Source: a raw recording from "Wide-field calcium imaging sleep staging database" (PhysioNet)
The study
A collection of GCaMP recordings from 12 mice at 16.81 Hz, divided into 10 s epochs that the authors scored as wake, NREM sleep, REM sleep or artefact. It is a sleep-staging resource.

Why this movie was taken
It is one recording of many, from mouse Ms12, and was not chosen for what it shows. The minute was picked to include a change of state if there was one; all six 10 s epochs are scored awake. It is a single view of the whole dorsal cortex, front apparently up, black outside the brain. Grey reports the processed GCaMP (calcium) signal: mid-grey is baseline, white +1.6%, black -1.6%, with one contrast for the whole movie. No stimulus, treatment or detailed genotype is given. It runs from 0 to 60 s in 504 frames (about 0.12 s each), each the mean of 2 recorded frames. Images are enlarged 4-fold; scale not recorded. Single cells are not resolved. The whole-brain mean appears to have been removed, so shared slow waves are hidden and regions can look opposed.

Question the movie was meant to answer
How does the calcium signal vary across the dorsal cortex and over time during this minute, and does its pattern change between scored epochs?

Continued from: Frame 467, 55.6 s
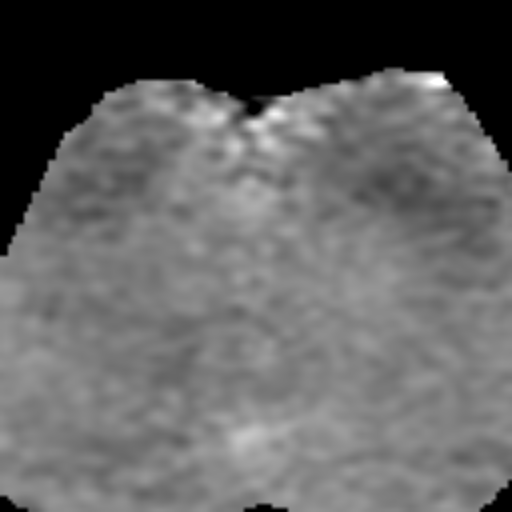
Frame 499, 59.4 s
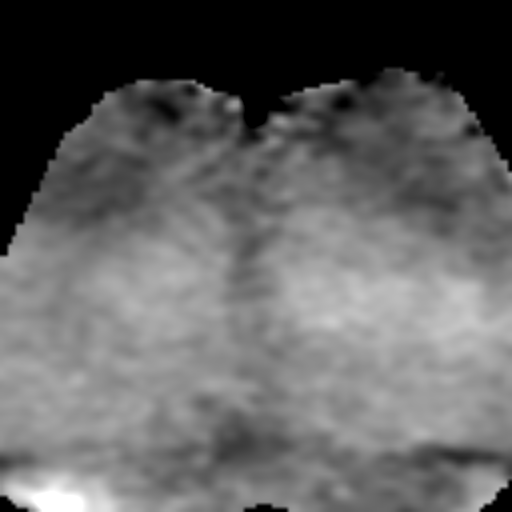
A new movement bout probably begins within wakefulness, and cortical activity is redistributed before the veins drop. Between bouts the cortex quietens: the frontolateral low largely eases by 56.2 s, and the posterior midline rise peaks with the frontal midline at 56.4 s, then fades by 56.9 s. A lateral patch in one hemisphere flickers weakly at 58.0-58.2 s, too briefly to count as sustained recruitment.

From 58.8-58.9 s frontolateral cortex, probably orofacial motor and sensory areas, falls on both sides, reaching about 0.6% below average by 59.4 s. Over the same half-second a broad central and lateral rise, probably somatosensory, builds in both hemispheres and peaks in one. The sagittal sinus and venous confluence change little until 59.4 s, though the frontal midline is already low, so mean removal adds only about 0.1%. Motor drive or sensory feedback that favours central over orofacial cortex fits this gradual start.

One posterior corner brightens slowly from about 57 s and nears saturation by 59.4 s, when vessel-like dark lines appear near both corners. Gradual displacement, perhaps with tilt, therefore probably precedes the venous drop. The pattern resembles the disturbances at 6, 31.5 and 38 s, as expected if movement, rather than a change of sleep state, shapes this minute.

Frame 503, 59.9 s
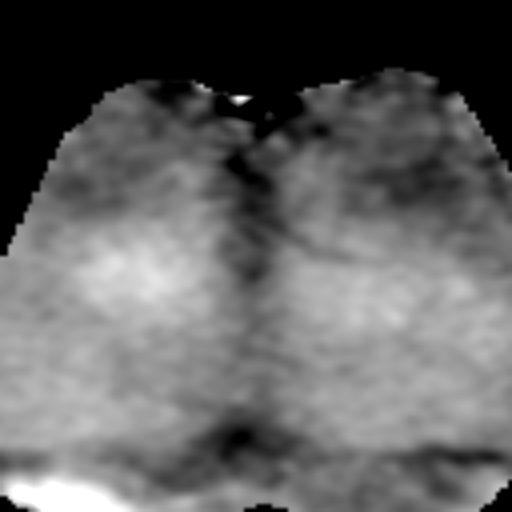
The movement bout probably deepens, as activity in somatosensory cortex shifts from one hemisphere towards the other. The hemisphere with the lateral patch leads at 59.4-59.6 s, its peak spreading medially into a band. By 59.8 s the opposite hemisphere has a compact central patch, probably limb or trunk cortex, which stays brightest at 59.9 s while the first band weakens. Mean removal lifts both sides alike, so it cannot explain this exchange. Changing sensory feedback or motor drive could, although brain tilt may contribute.

The large dorsal veins drop in two steps: the frontal midline falls at 59.5 s and partly recovers, then the sagittal sinus and venous confluence fall together at 59.8 s, with a thin, tributary-like line from the midline. This repeats the pattern at 31.8 s and fits venous volume change. The persistently saturated posterior corner and vessel-like edge lines indicate sustained displacement too. The minute ends in another wake-like bout, with no sign of a state change.

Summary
Awake dorsal cortex works as paired regions coupled by callosal axons and shared subcortical input; firing admits calcium, which GCaMP reports over a few tenths of a second or more. Here, quieter periods alternate with disturbances that probably accompany movement. At first (0-5 s) the midline stays slightly high and central cortex slightly low. From about 6 s the large dorsal veins and frontal edge reverse within about 0.12 s, too fast for GCaMP and probably reflecting brain shift or venous volume change. Paired central patches, probably limb or trunk somatosensory cortex, outlast one such reversal (7.9-8.3 s), then fade by about 8.7 s. Similar territories rise near 21.6, 23.4, 25.4, 31.5, 37.6-39.1, 53.6-54.2 and 59-60 s, often unequally between hemispheres; at 25.4 s they do so without a deep venous drop. Frontolateral cortex, probably orofacial, often moves the opposite way: it is low as bouts build (6, 37-38, 59 s) and high when central cortex is low (13.6, 43.4 s). Medial frontal and posterior midline cortex sometimes rise together (22.7, 33.5, 40.9 s), but lie over the sagittal sinus. Calmer stretches recur near 16-20, 27-30, 45-50 and 56-57 s, and the minute ends in a strong bout.

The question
The movie answers partly. Regional variation is clear: 0.0 s is nearly uniform, 8.3 s has paired central patches, 13.6 and 43.4 s have frontolateral highs with central lows, 39.6 s has matched dips, and 59.9 s a broad central rise beside low frontal cortex, sinus and venous confluence. How much is neuronal is uncertain, because motion, blood and mean removal contribute. Venous swings move the rest of the cortex oppositely by about 0.1-0.25%, less than the 0.4-1% reached by the clearest patches.

No lasting change marks the epoch boundaries: regional contrast averages 0.23-0.27% in every epoch, while single seconds range from 0.19 to 0.49%. Since all six epochs are wake, the movie cannot compare sleep with wake. In another recording of this mouse that includes NREM, the same contrast measure did not separate the states either, so its steadiness here is weak evidence. Mean removal also hides shared slow waves.

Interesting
1. Somatosensory dominance shifts between hemispheres within about half a second to a second (31.8-32.6, 38.4-39.0 and 59.5-59.9 s). Alternating limb use or feedback could drive this. Confidence is moderate that the asymmetry is neuronal, since mean removal acts alike on both sides, low on its cause. Limb video or muscle recordings, with a calcium-insensitive reflectance channel, would test it.

2. Medial central cortex dips below the brain average after several bouts (8.8, 22.4, 33.0, 39.6 and 51.8 s), yet central lows also appear later or without a clear bout, with frontolateral highs (13.6, 43.4 s). Reduced firing, arriving blood or competition between body and orofacial networks could be responsible. Confidence is moderate that the dip and the opposition recur, low on mechanism. Movement-triggered averages without mean removal, with face and limb video, electrical recording and haemoglobin imaging, would separate these.

3. The sagittal sinus and venous confluence fall together at 31.1, 31.8, 38.9, 51.2 and 59.8-60.0 s and surge together at 6.6, 7.9 and 38.1 s, suggesting that movement changes venous volume, perhaps through abdominal pressure. Confidence is fairly high that a vascular or mechanical process contributes, low on the direction of volume change. Abdominal muscle recordings with vessel-diameter imaging and motion tracking would test it.

